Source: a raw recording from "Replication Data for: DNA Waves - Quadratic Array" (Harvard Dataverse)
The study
Cell-free polymer biophysics. Solutions of purified, fluorescently stained DNA are driven by pressure through a microfluidic channel with a square array of fixed micropillars (pitch about 18 µm). DNA length, concentration, buffer and pressure vary between recordings. There are no cells or enzymes, and single molecules are not resolved.

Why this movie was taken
It is one of many condition recordings, not chosen for what it shows, and may be uneventful. Sample: 20 kbp DNA, 422 ng/µL, 5x TE with beta-mercaptoethanol (probably 3%). Per the file name, pressure changed from 0 to 1500 mbar during recording; the times of change are unknown. Single widefield fluorescence view, 10x, probably mid-array. Grey is DNA-bound dye (YOYO-1 per the paper); brightness roughly follows local DNA amount and illumination. Pillars and walls are dark. Flow direction along the channel is not recorded. About 2.13 µm/pixel (inferred). Whole recording: 475 frames, 63.1 ms apart, 0 to 29.93 s, exposure 19 ms. Raw frames were averaged in time bins, blurring fast motion, and resized; fluid can pass several pillars between frames. Contrast is fixed within this movie but not comparable with others.

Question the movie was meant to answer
How, if at all, does the distribution of DNA fluorescence among the pillars change over time as the driving pressure is changed?

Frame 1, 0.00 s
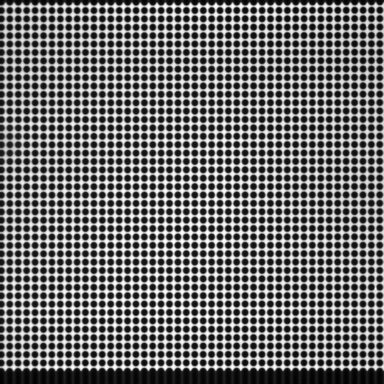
The system is a crowded solution of dye-stained 20 kbp DNA filling the spaces of a fixed pillar lattice. At rest, each molecule should be a coil somewhat under a micrometre across, much smaller than the gaps between pillars. Longer λ DNA at 400 µg/mL lies about four times above its overlap concentration and relaxes in about 1.4 s (PMC10893274); scaling those values to 20 kbp, I estimate about twofold overlap and relaxation in roughly 0.3 s. The solution should therefore be weakly semidilute and viscoelastic. Flow through the array repeatedly squeezes it through gaps and stretches chains around posts, while thermal motion recoils them. If flow deforms them faster than they relax, elastic stress can build up. In square arrays, fast flow of concentrated λ DNA produces regular, device-scale waves of concentration and chain orientation (PMC10893274). Raising the pressure from 0 to 1500 mbar tests whether anything similar happens here.

For now, the DNA is spread almost evenly: the fluorescence is similar from gap to gap between the two side walls, with no bands, streaks or depleted wakes behind pillars. This fits a solution at rest or flowing gently, but uniform DNA would look the same while moving, so one frame cannot show whether flow has begun. A faint, broad dim patch at one end of the view is probably uneven illumination or an out-of-focus obstruction; if it stays put when pressure rises, it is not DNA being depleted.

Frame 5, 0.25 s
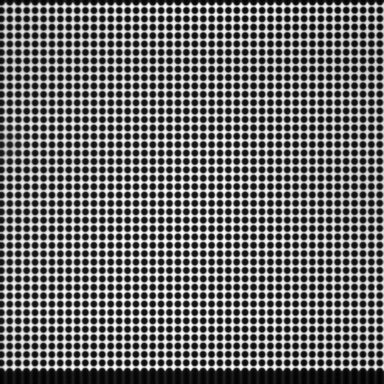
The DNA solution did not visibly change over this quarter second. Fluorescence stays even from gap to gap, and no bands, streaks or depleted wakes appear around the posts, so any elastic stress in the chains has not become strong or organised enough to redistribute DNA on the scale of the lattice.

This is a short test. Coils of this length probably diffuse less than a micrometre in 0.25 s, so Brownian motion alone could not noticeably reshape the concentration between pillars; a quick change would need flow. The steady pattern fits a solution still at rest, or one flowing too gently to stretch its chains faster than they recoil, and the frames cannot separate these.

The dim patch at one end has stayed in place. That suits uneven illumination or an obstruction, but a depleted region in still fluid would also stay put, so the real check must wait for clear flow.

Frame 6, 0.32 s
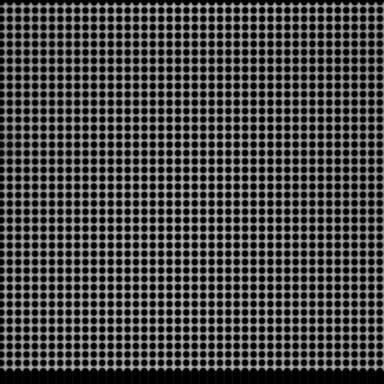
The DNA solution probably did not change here; the light reaching the camera did. Fluorescence falls by roughly a third within one 63 ms frame step, by a similar amount in every gap, and the faint glow over the pillars and walls falls too. No front crosses the array, and no bands or depleted wakes form behind posts.

A real loss of DNA is hard to fit to this. Coils diffuse well under a micrometre in this time, and replacing the roughly 0.8 mm of solution in view would need flow of more than 10 mm/s, bringing in equally dilute DNA everywhere. Bleaching or dye release should be gradual, yet the signal was steady before. A step in lamp output or exposure is the simplest explanation.

The dim patch stays in place, but flow is still not evident, so its cause remains open. From here, evenness between gaps is a safer guide to DNA distribution than absolute brightness compared with earlier frames.

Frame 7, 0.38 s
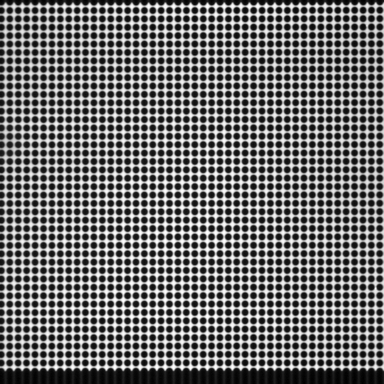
The DNA solution probably still has not changed: fluorescence recovers within one 63 ms step to within about 0.1% of its earlier level, by nearly the same proportion in every gap, and the faint glow over the pillars and walls returns with it. No front enters from either end, and no bands, streaks or wakes form around the posts. For chains to cause this, DNA would have to leave and refill the whole lattice evenly in about a tenth of a second, far too fast for diffusion and implausible for flow.

The earlier idea of a lasting step in lamp output or exposure now looks wrong; this was a one-frame dip. With 19 ms exposures averaged into 63 ms bins, perhaps three per bin, one dark exposure would remove about a third of the signal, as seen.

The dip therefore says nothing about pressure or elastic stress. The dim patch dips and recovers in place, and flow remains undetected.

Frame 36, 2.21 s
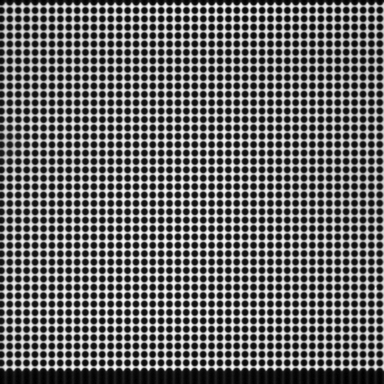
The DNA solution stays still and even for most of these 1.8 s, then begins to respond in the very last step. Up to about 2.15 s its fluorescence is steady to about 0.1-0.2%, with no drifting unevenness, bands or wakes, which fits a solution at rest; it also leaves little room for bleaching of the dye.

Between 2.15 and 2.21 s the whole view dims together by about 4%. The loss is largest, about 8%, in the narrow throats where posts flank each lane, and smaller, 2 to 3%, in the wider spaces. A lamp dip would lower every bright place by nearly the same fraction, and no front enters from either end. A sudden start of flow is a better explanation: fluid accelerates through the throats, so chains there should stretch and align first, and aligned, dye-bearing DNA may send less light to the camera. That optical step is a guess.

The dim patch at one end remains in place.

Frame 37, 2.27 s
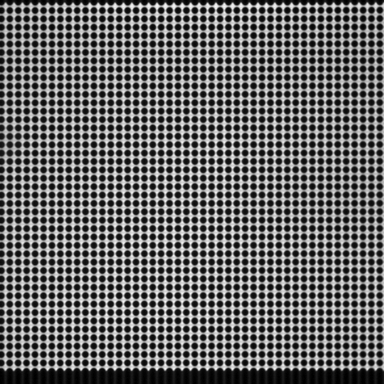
The DNA solution is now flowing, and the chains in the lanes respond differently from those beside the posts. Fluorescence falls along the middle of the lanes that run parallel to the side walls, to about 85% of its resting level, and stays higher close to the posts, in nearly the same way in every unit of the lattice. The earlier dip kept the pattern within each gap, so a lamp or exposure dip alone would not explain this.

The total signal also drops, by about 10% from rest, everywhere at once. Chains pushed across streamlines toward slower fluid near the posts could redraw each gap, but they would not remove light from the array as a whole, and neither would a simple shift of focus. Sudden alignment of stretched chains, so that their bound dye absorbs or emits less toward the camera, could do both, and is the better guess; some sideways migration may add to it. True depletion is not established, since poorer solution would have to reach the whole view within about a tenth of a second.

No array-wide waves appear. The end patch stays put, as uneven illumination or an obstruction would.

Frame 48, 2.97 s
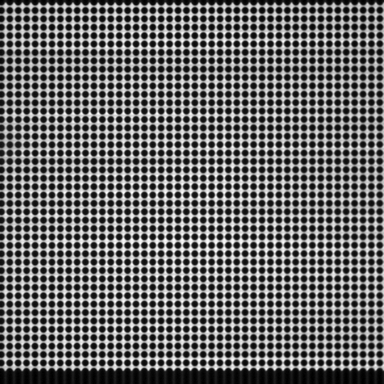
The DNA solution is flowing fast, and its fluorescence has become uneven in lanes drawn out along the channel. Faint bright and dim lanes at one place reappear about 0.4 mm away one 63 ms step later, always from the greyer end toward the end with the fixed dim patch. That gives the flow direction and a speed of about 7 mm/s, if the differences ride with the solution. At this speed each frame smears a compact patch over some twenty pillars, so the lanes' length is partly motion blur; diffusion across several pitches would take minutes or longer.

The differences are only a few percent. They may be richer and poorer DNA arriving from upstream, or chain alignment varying as elastic stress builds around posts; no sharp or regular waves have formed.

The lane centres recover only slightly and remain about 10% below rest, and the array as a whole about 6 to 7% below, in similar proportion at both ends. Dimming that lasts through several chain relaxation times is more than a passing start-up response: it fits chains kept stretched by steady flow. The greyer end and the end patch are no greyer relative to mid-array than at rest, so both are mainly illumination.

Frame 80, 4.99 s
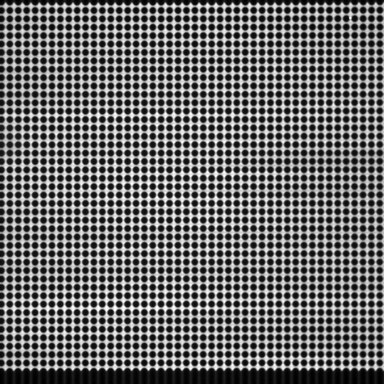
The DNA solution settles into a steady, fast, uneven flow. Over these 2 s its lane-to-lane unevenness grows by about a quarter to a third, from under 3% to about 3.5%, then levels off by about 4 s, while the lane centres stay about 8 to 10% dimmer than at rest. The interval spans several chain relaxation times, so both features must be maintained by the flow. The faint lanes keep passing downstream at about 7 mm/s throughout the view, not only at the greyer end. Keeping much of their pattern over 0.4 mm, they look more like differences carried in from upstream than ones made afresh at each post, although stress farther upstream may have produced them.

Two small bright specks, probably DNA aggregates or stained particles, lodge near one side wall, one after the other. Each sits in the gap between successive posts of a row for about a fifth to a third of a second, although fluid in the neighbouring lanes passes many posts per frame. The pocket behind a post is therefore slow enough to hold an object briefly. Slow or recirculating fluid would do this; sticking to the post is also possible.

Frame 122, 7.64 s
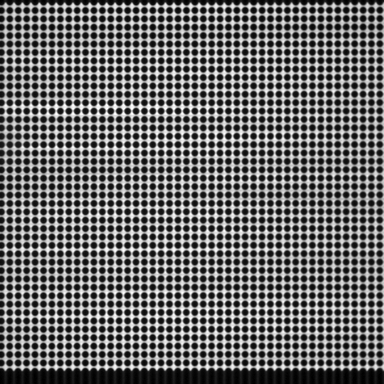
The flowing DNA solution keeps carrying faint lanes of unequal signal downstream. Narrow streaks, one or two lanes wide and many pillars long, lie parallel to the side walls. The brightest, about 10% above its usual level, lies in the upstream half of one lane and 63 ms later in the downstream half, a shift of about half a millimetre. It therefore travels at roughly 8 to 9 mm/s, near the speed of the other lanes. Streaks at different lanes appear and vanish between looks about 0.4 s apart, so they are passing fluctuations rather than fixed lanes of enriched DNA. Diffusion between lanes would be much slower, so flow must be renewing them.

The streak is soft and keeps its brightness as it moves, as a parcel of richer DNA, or of less strongly aligned chains, would. Averaging three exposures at this speed smears any patch over about 0.4 mm, so the parcel itself may be compact. A much brighter, narrow flash in another lane near the downstream end is more likely a stained particle.

The specks lodged near the side wall are gone. No regular waves have formed, and the fixed dim end patch persists.

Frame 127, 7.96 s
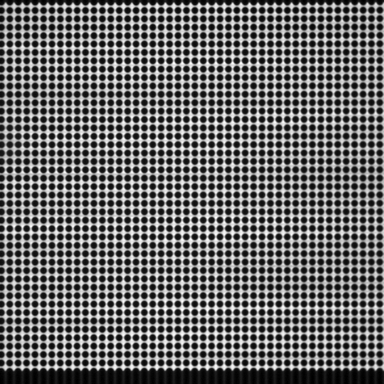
The DNA solution stays in the same uneven flow, and the bright streak proves to be a brief visitor rather than a lane enriched in DNA. It is gone by the next 63 ms step and does not return over the following quarter second. Diffusion could not erase a streak about 20 pillars long that fast, but the flow can: already in the downstream half of its lane and moving at several millimetres per second, it had only a short way to go before leaving the view.

Its soft outline and modest brightness, about 10% above normal, fit a parcel of richer DNA or less aligned chains carried with the solution better than a dense stained aggregate, although the smear of a faint aggregate cannot be ruled out.

Elsewhere, faint bright and dim lanes keep passing through the whole view at about 7 mm/s without growing or organising into waves. The lane centres stay dimmer than at rest, so the chains there have not relaxed. The dim patch at the downstream end stays fixed.

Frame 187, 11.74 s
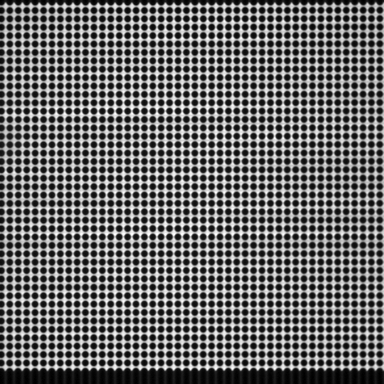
The DNA solution holds the same uneven flow for another 3.8 s, with no sign of growth, settling or a second response that might mark a further pressure change. Bright and dim lanes keep crossing the whole view at about 7 mm/s, so the solution in view is replaced about every tenth of a second, some thirty times in this interval.

Two kinds of unevenness are now separable. The passing lanes largely keep their pattern over 0.4 mm in one frame step, which favours solution that arrives already uneven; its origin, whether in the sample or in elastic stress farther upstream, is out of view. A second part stays: averaged over seconds, the half of the channel nearer one side wall keeps about 3 to 4% more of its resting signal than the other half, and the same lanes remain slightly better or worse off. A steady inflow that differs across the channel could do this, as could lanes that run at different speeds and align chains differently. In every lane the centre also stays dimmer than at rest. No DNA visibly accumulates on posts.

Strong stress remains possible although the unevenness is small, since chains pass each post in a few milliseconds, far faster than they recoil.

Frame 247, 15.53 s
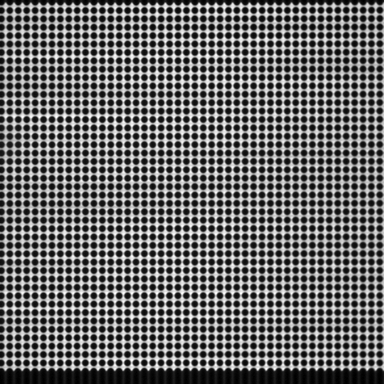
The DNA solution keeps flowing in the same steady, uneven state for another 3.8 s, neither settling nor building into array-wide waves. Its fluctuations cross the entire view, from the greyer, upstream end to the end with the fixed dim patch. Near that downstream end, faint dim lanes, one or two gaps wide, lie along the channel and occupy different lanes at each look.

A soft bright streak now fills part of a lane there. It is only about 5 to 7% above its lane's usual level, no stronger than other passing differences, so a parcel of richer or less aligned DNA is more likely than a dense aggregate. Bright and dim lanes then have the same simple explanation: neighbouring lanes carry solution that differs slightly in DNA amount or in chain alignment. Elastic stress upstream could produce either, as could uneven incoming solution.

These passing lanes ride on a lasting background, in which lane centres stay dimmer than at rest and one half of the channel keeps slightly more signal than the other. Neither deepens clearly here, so DNA is not progressively trapped or lost, and there is no second response to pressure.

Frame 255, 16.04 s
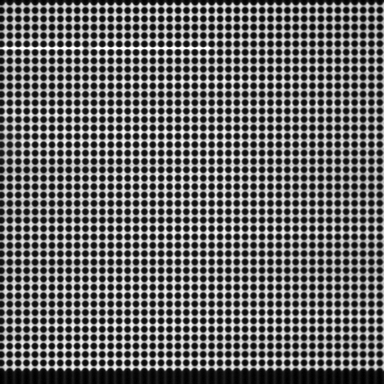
The flowing DNA solution carries a dense object through the view, which confirms the direction: from the greyer end toward the end with the fixed dim patch. A very bright streak first occupies the upstream part of one lane, then 63 ms later fills the downstream half of the same lane, as expected for a passing stained aggregate or dense DNA thread. Short breaks in the streak recur about 270 µm apart, as gaps between exposures 21 ms apart would, giving about 13 mm/s. The softer bright and dim lanes move at about 7 mm/s, so the object, probably riding the fast centre of its lane, outruns the average pattern almost twofold.

At such speeds, the solution passes a post every 1 to 3 ms, and crosses the view in about 0.1 s. With a relaxation time near 0.3 s, chains would have almost no time to recoil between posts: the relaxation time is of order a hundred times the passage time, so elastic stress could be high. The object keeps to one lane, however, giving no sign of strong sideways flow there.

Faint dim lanes persist without organising into waves.

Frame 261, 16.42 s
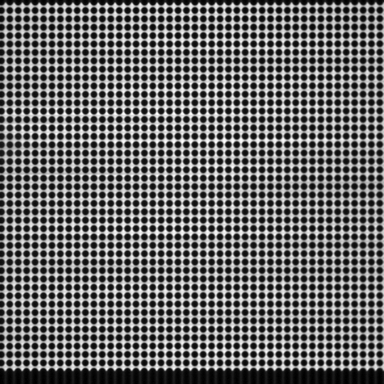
The DNA solution keeps flowing in its steady, uneven state, and the dense object has left the view without altering its lane. By the next 63 ms step that lane matches its neighbours, and it stays that way for the remaining third of a second. This fits an aggregate or thread carried out past the end with the fixed dim patch. It shows no sign of having snagged on a post or left a lasting trail of DNA.

Faint bright and dim lanes, about one gap wide, change from step to step without growing or spreading into a wave. Most of the solution in view is renewed in one to two steps, yet a lane can still be matched to its next position about half the view downstream, so these are mainly travelling parcels. They may differ in DNA amount or in chain alignment; elastic stress upstream or uneven incoming solution could be the source. The upstream greyness does not travel with them, so it is mainly illumination, not depleted DNA.

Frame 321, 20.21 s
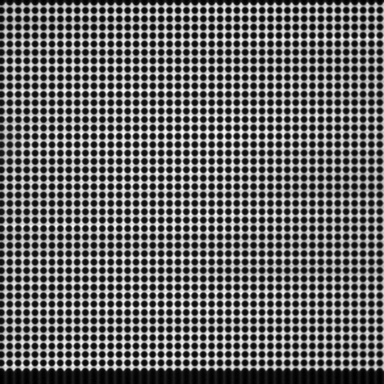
The DNA solution continues in the same uneven flow for another 3.8 s, without settling, building into waves or showing a second response to pressure. Its bright and dim lanes still pass downstream at about 7 mm/s, so the solution in view has been replaced some thirty times and these differences are being resupplied. Their strength has crept up only slightly since the flow settled. The lane centres stay about 9% below rest, and one half of the channel still keeps more signal than the other. This lasting part means the array is not simply returning to an even state between fluctuations.

A stained speck, probably an aggregate, sits for about a tenth of a second in the gap between successive posts of one row near 19.3 s, again showing that the pocket between posts can hold an object while fluid in the neighbouring lanes races past.

A soft bright streak now extends through the upstream half of a lane nearer a side wall, where 63 ms earlier there was only a trace at the upstream edge. That advance matches the flow speed, so it is either a parcel of richer DNA or an object smeared along its track. It stays within one lane, without visible sideways deflection.

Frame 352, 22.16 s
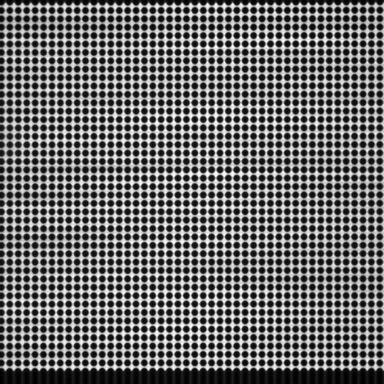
The DNA solution begins to slow: this is its second response. Until about 20.6 s the faint lanes still race downstream at about 7 mm/s, but then they take longer and longer to cross, at about 3.5 mm/s near 21.1 s and close to 2 mm/s by the end. The driving pressure was therefore probably lowered or switched off near 20.7 s. A gradual decline, rather than a sudden halt, would fit elastic tubing or channel walls slowly releasing stored pressure.

The chains respond to the slower flow. Total fluorescence rises by about 2%, and the lane centres regain a little of what they lost at start-up, as they should if less strongly stretched chains align less. The solution still takes only some 10 ms to pass a post, so full recoil is not expected yet.

The streak near the side wall leaves, and a compact speck stays for one frame between two posts in that lane. Further soft bright streaks cross at the same falling speed as their neighbours, so they look like parcels of richer DNA. Several dim lanes, one or two gaps wide and up to about ten pillars long, now lie toward the downstream end. With less motion blur, such lanes show their true shape better; clearer lanes need not mean a stronger instability.

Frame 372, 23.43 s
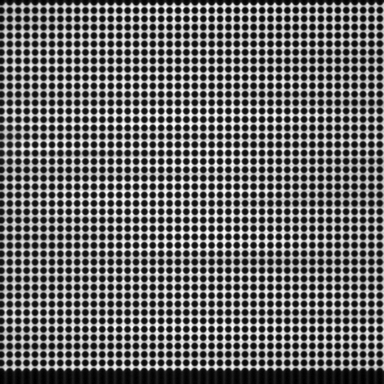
The DNA solution keeps slowing, from about 2 to 1.4 mm/s, and its unevenness can now be watched as parcels drifting downstream. A bright one about 0.4 mm long enters one lane at the upstream end near 22.8 s and leaves at the other end near 23.4 s, at about 1.4 mm/s. Motion blur at this speed is only about five pillars, so it really is a long stretch of richer DNA or less aligned chains, not a compact aggregate.

A dim lane about one gap wide, around 10% below average and some twenty pillars or more long, follows the same course elsewhere, reaching from the upstream half past mid-view. 0.2 s earlier it lay closer to the upstream end, so it too is drifting with the flow. Long, narrow parcels that stay in their lanes are what shear along parallel lanes would make from less regular patches upstream. Poorer solution or persistent chain alignment could give the dimming.

The contrast between lanes is greatest around 22.9 s, probably helped by reduced blur. Mean fluorescence keeps climbing toward its resting level, consistent with chains relaxing. No array-wide waves appear.

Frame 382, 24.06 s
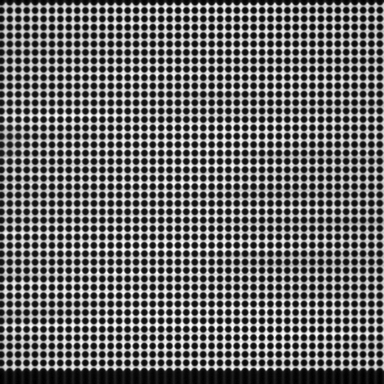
The DNA solution continues to slow, to about 1 mm/s, and the long dim lane is carried out of view. Its dimmest part, past mid-view at the start of the interval, reaches the downstream end by about 23.7 s. Gaps through the middle of that lane then match their neighbours again, so poorer DNA or altered chain alignment did not settle into a fixed depleted channel. Diffusion along so long a stretch would be far too slow to refill it; the following, richer solution replaced it.

A second, shorter dim stretch enters the same lane at the upstream end near 23.9 s and has begun to move inward. It is a new parcel rather than the old one. Repeated dimming of one lane fits a lane fed from the same uneven place upstream, in the half of the channel that was also the dimmer one during fast flow. Other faint dim and bright stretches drift at the same pace without growing into waves.

Fluorescence has risen to about 97% of its resting level. Passage from post to post now takes nearly 20 ms, still shorter than chain recoil, so some stretching should remain.

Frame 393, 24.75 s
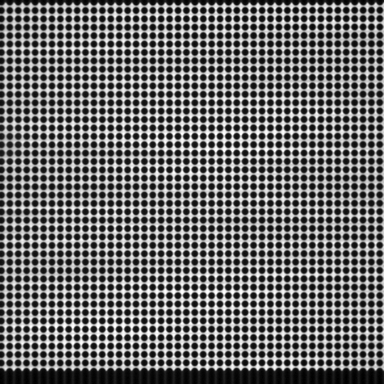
The DNA solution drifts on at about 0.8 to 1 mm/s, still slowing, and the dim stretches seen toward the upstream end are carried with it. The one in the repeatedly dimmed lane is near the upstream end at first, reaches mid-array by about 24.4 s, and lies toward the downstream end by the close of the interval, moving at about 0.8 mm/s. It fades on the way, from about 10 to 7% below its surroundings, but does not vanish. Neither does it become a lasting depleted channel, because richer solution follows it.

The fading suggests that the parcel is being stretched out and mixed with neighbouring lanes, or that its chains are relaxing as the flow eases; the images cannot tell these apart. Other soft bright and dim stretches keep to their own lanes and move at a similar pace, so sideways exchange is weak. There are no waves.

The overall fluorescence changes little here, staying near 97% of its resting level, so the recovery of the lane centres proceeds slowly while the flow remains fast enough to pull on chains between posts.

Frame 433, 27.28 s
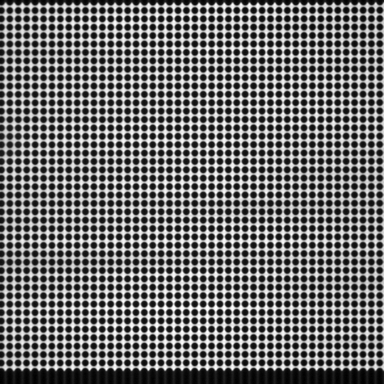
The DNA solution slows from about 0.7 to 0.3 mm/s, and one large dim parcel takes almost 2 s to cross the view. It enters the repeatedly dimmed lane near 25.1 s, broadens to one or two gaps wide and some thirty pillars long, reaches mid-array by about 26 s and the downstream end by about 27 s. It starts 14 to 16% below its surroundings and fades to about 11%. No special mechanism is needed to keep that lane dim for so long: the parcel simply lingers because the flow is slow. Its origin, whether poorer DNA or altered chain alignment prepared upstream, remains unknown, although chains should increasingly relax at this pace, which favours a real difference in DNA amount.

Stained specks act as tracers. One moves downstream near a side wall, stops between two posts from about 25.9 to 26.3 s, then moves on, so objects do sometimes snag briefly. Another drifts steadily at about 0.2 mm/s, somewhat slower than the bulk pattern.

Fluorescence climbs back to its resting level, and the lane centres come within a few percent of theirs. This recovery alongside falling speed supports chain stretching as the cause of the start-up dimming.

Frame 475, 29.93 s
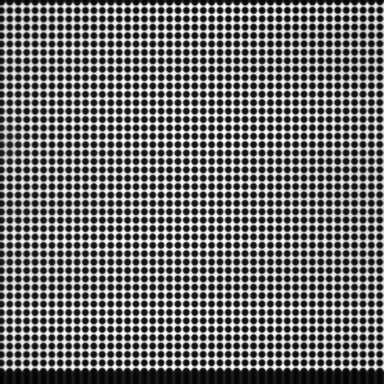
The DNA solution creeps nearly to rest as the recording ends, slowing from about 0.25 to roughly 0.1 mm/s. The last of the large dim parcel leaves, and the remaining soft lanes fade over about 2 s. Weakening flow lets chains recoil: passage from post to post now takes about 70 to 200 ms, approaching the estimated relaxation time, so little stretching should remain. The lane centres have accordingly regained their resting brightness.

The solution does not return exactly to its starting state. Mean fluorescence ends about 2% above the start, so bleaching is not the dominant change. Unevenness across the channel falls but stays near 2.6%, about twenty times its value before flow: the half nearer one side wall is about 5% richer, and parts of the other half up to 2% poorer, than at the start. Because the chains are now close to relaxed, this difference probably reflects real DNA amount, carried in by the flow and left behind when it slowed.

The end patch keeps the same relative dimness through rest, fast flow and this calm, so it is almost certainly an obstruction or uneven illumination. The array shows no regular waves and no build-up of DNA on posts.

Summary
Overlapping 20 kbp DNA chains form a viscoelastic solution among fixed posts. Flow stretches and aligns chains, thermal motion recoils them, and elastic stress can build when stretching wins. From 0 to 2.15 s the DNA was still and even, apart from a one-frame dip at 0.32 s that was probably a dark exposure. Flow began at about 2.2 s: the array dimmed by 4% and then, at 2.27 s, by 10%, most strongly along lane centres. It levelled off 6 to 7% below rest and stayed there until about 20.6 s. Throughout that time, bright and dim lanes a few percent apart passed through at about 7 mm/s, from the greyer end toward the end with the fixed dim patch. A dense object near 16 s moved at about 13 mm/s, while other specks lodged briefly between posts. From about 20.7 s the flow slowed, to about 2 mm/s by 22.2 s, 1 mm/s by 24 s and roughly 0.1 mm/s at the end. Long bright and dim parcels could then be followed downstream, and the largest dim one took almost 2 s to cross around 26 s. Lane centres recovered, but the channel ended with one side about 5% richer than at the start.

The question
The movie answers this largely. DNA fluorescence changed from even (0.00 s) to dimmer, especially along lane centres (2.27 s), then stayed so under steady flow with fine travelling lanes on top (11.74 s). It recovered gradually as the flow slowed (22.16 to 29.93 s). One half of the channel kept more signal than the other throughout the flow, and part of that difference remained at the end. No regular waves appeared, nor any build-up of DNA on posts. The sequence fits pressure raised near 2.2 s and lowered near 20.7 s; the change in flow speed is seen, but no frame shows the pressure itself. During fast flow, fluorescence cannot separate DNA amount from chain alignment, and averaging 63 ms at 7 mm/s smears detail over some twenty pillars, so fast waves or sharp wakes could be hidden.

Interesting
1. Lane centres dimmed almost at once when flow began, stayed dim for some 18 s, and recovered as the flow slowed. The whole view lost light, which neither local migration nor a simple focus shift would do. This suggests that stretched, aligned chains send less dye signal to the camera, rather than bleaching or lost DNA. Confidence is moderate. Polarised imaging, compared with a free dye that does not bind DNA, would test it.

2. The bright and dim lanes travelled with the flow and kept to their lanes, and one lane was dimmed by several successive parcels. They are therefore probably carried in from upstream, not made locally. Regular waves occur in square arrays with longer λ DNA at similar concentration (PMC10893274); their absence here would fit shorter chains that overlap less and relax faster. Confidence is moderate for transport, low for origin. A view of the inlet and faster imaging would separate poor mixing from upstream elastic stress.

3. Compact specks sometimes stopped for a tenth to a third of a second between successive posts while fluid raced past beside them. Slow or recirculating pockets behind posts could hold them, as vortices between pillars are known in related arrays (PMC10603618); sticking to the post is also possible. Confidence is moderate that they stopped, low on why. High-magnification imaging with inert beads would help.

